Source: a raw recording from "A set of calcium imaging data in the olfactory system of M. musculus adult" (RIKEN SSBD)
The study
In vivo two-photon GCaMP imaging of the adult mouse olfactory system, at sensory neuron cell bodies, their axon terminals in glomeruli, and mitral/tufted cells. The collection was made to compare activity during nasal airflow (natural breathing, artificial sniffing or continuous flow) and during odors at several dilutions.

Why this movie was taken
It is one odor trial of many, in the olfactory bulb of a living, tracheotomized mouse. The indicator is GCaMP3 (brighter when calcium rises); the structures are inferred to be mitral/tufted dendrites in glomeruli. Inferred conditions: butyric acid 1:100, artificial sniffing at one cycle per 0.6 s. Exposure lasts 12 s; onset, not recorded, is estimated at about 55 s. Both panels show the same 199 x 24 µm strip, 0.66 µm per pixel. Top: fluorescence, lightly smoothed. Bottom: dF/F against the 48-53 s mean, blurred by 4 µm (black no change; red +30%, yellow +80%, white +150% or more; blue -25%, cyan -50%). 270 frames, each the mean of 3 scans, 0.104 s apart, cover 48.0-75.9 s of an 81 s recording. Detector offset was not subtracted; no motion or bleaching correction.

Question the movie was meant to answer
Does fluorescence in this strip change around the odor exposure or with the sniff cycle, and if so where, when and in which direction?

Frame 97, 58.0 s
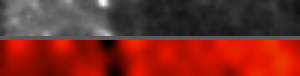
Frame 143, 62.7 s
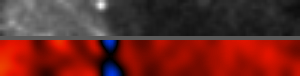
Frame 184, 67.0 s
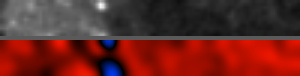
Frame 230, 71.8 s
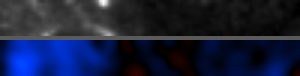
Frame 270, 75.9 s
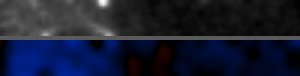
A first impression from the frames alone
The neuropil answers odor strongly until its last pulse, then ignores plain airflow on the following sniffs. The neuropil is still about +40% at 66.7 s. By 67.9 s it is well below baseline, and the notes found no sniff rhythm from 68 to 71 s, while the neighbouring tissue kept pulsing. General fatigue of the sensory neurons is therefore too simple, because the same pathway gave a nearly full-size odor pulse just before the airflow response was missing. Inference: adaptation may have raised the threshold so that odor still exceeds it and weak airflow drive does not, or odor may have selectively switched off the mechanical response. Inhibition persisting after odor would look similar. Recovery is slow, reaching about 40% after 8-9 s.

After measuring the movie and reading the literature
After odor, neuropil stops following plain air sniffs
In one small field of a mouse's smell-processing brain region that normally pulses with each sniff, in 4 of 4 trials the odor pulses stayed strong through twelve seconds of butyric acid, but afterwards the sniff pulses nearly vanished for two to three seconds and were only about 40% back by seven to nine seconds.

Cause and site could not be tested: the dataset offered no axon-terminal, blank or drug recordings and no flow trace. What follows concerns one field, one odor and four repeat trials.

Before odor, the neuropil brightens with each 0.60 s artificial sniff of presumably plain air. Butyric acid roughly doubles these pulses and raises their mean. The question was whether the pulses vanish when odor ends although the odor response had not worn out.

They nearly do, in 4 of 4 trials. In the main movie the sniff-locked amplitude is 0.140 before odor and still 0.258 over its last 2.5 s, with final pulses as tall as early ones. After about 66.9 s fluorescence decays to 33% below baseline. Across trials the rhythm falls to 2-6% of normal at 0.9-2.1 s and 4-11% at 2.1-3.3 s, then returns to 36-41% by the end. The loss covers the area: 69 of 72 blocks fall below 20%, while all 72 pulse harder than normal late in odor. Motion is noticeable in the main movie but small in the other three.

Airflow did not simply stop. Tissue on the right keeps at least 55% of its rhythm in every window of every trial. For the first 2-3 s those pulses are partly residual odor, a limit the first reader did not note. Later they return near the airflow phase while the left is still at 15-22%. A modest fall in flow remains possible.

The fall below baseline is mostly what loss of drive predicts: before odor, drive between sniffs is already near zero when the post-odor decay and floor are applied. One measurement goes against this as the whole story. In 4 of 4 trials the mean has recovered less (21-35%) than the pulses (36-41%), so added inhibition, shorter pulses or slow bleaching may contribute.

The first reader's logic is partly supported. Uniform fatigue fails; a raised threshold or shifted dose-response curve fits. I favour desensitised input (about 0.5) over inhibition in the bulb (about 0.3), since seconds-long recovery suits receptor neurons and suppressed mitral/tufted calcium usually accompanies reduced glutamate. A separate shutdown of mechanical sensing cannot be distinguished, nor can trace odor be excluded as the source of the ordinary pulses.

The likely source paper could not be opened, and its supplement may plot these traces. The nearest paper opened, PMC8474650, describes adaptation to odor; left as new is loss of the plain-air rhythm straight after a full-size odor pulse. I call it a repeatable new case of a known kind.

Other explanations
1. Sustained inhibition in the bulb or mitral/tufted after-hyperpolarisation, about 0.3. For: level below baseline, and the mean lagging the pulses in 4 of 4. Against: must nearly silence the rhythm for 2-3 s and lift over more than 8 s; undershoot mostly explained without it. Not excluded.
2. Airflow stopped or weakened when the valve closed, about 0.08. Against: right tissue keeps 0.60 s pulses in 4 of 4. Caution: in the first 2-3 s these are nearer the odor phase with a raised mean, so partly residual odor (which itself needs flow); from 4.5-5.7 s they are near the airflow phase at 60-88% of normal while the left is at 15-22%. The right also ends at 67-78%, so a modest flow reduction is possible.
3. The 'plain airflow' pulses are responses to trace odor and the loss is ordinary odor adaptation, about 0.1. Not testable without a clean-air or no-odor control.
4. Imaging or processing artefact, below 0.02 (motion, bleaching, saturation, averaging). See tried_and_rejected.
5. Selective shutdown of a separate mechanical transduction: not separable from a threshold change here.

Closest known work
Nearest opened: PMC8474650 (passages): mitral/tufted cells adapt to repeated odor; cites substantial receptor-neuron recovery after 6 s. Same: adaptation over seconds. Differs: test stimulus is odor. Left as new: the rhythm under presumed plain air is lost right after a full-size odor pulse.
PMC13116878 (passages): airflow-driven glomerular activity, citing Iwata 2017 and Carey 2009 (about 50% of glomeruli at axons, 80% for mitral dendrites). Passages read do not describe its loss after odor.
PMC8059884 (passages): mitral/tufted suppression usually accompanies reduced glutamate. No such case in passages read.
PMC8092659 (passages): slow calcium removal leaves receptor neurons unable to fire to a second stimulus; mutant mice, odor stimulus.
PMC5719977 (opened by word search, no match; abstract): mitral cells adapt to background odor.
Connelly 2015 (title only, in a check's reference list): odorant receptors underlie mechanosensitivity, making shared adaptation plausible. Not opened; a guessed id returned an unrelated paper.

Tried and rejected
Could projection, averaging or excerpting produce it?
- Three-scan averaging: 0.104 s frames give nearly 6 samples per 0.60 s cycle and resolve the same rhythm before and during odor; it cannot remove it only afterwards.
- Spatial averaging (cancelling phases): rejected by 69 of 72 blocks below 20%.
- dF/F reference and blur: the gray panel was used.
- Motion: present in the main movie, small in three others with the same loss.
- Bleaching, duplicate frames, saturation: rejected.
- Excerpting: hides full recovery at 81 s, not the loss.
Measurements dropped or against: a check phases used a slightly wrong frequency (1.659-1.674 Hz) and were refitted. The deconvolved post-odor zero is circular because the floor is fitted there; only the pre-odor test counts. End-of-recovery amplitude/(mean-floor), 0.46-1.14 in a check, was first set aside as unstable; rechecked with a lower floor it is 0.47-0.81 against 0.42-0.48 before odor, so the mismatch is real in 4 of 4 and is reported against my reading. The earlier statement of 5% or less for 3 s holds in 2 of 4 trials only and is narrowed.

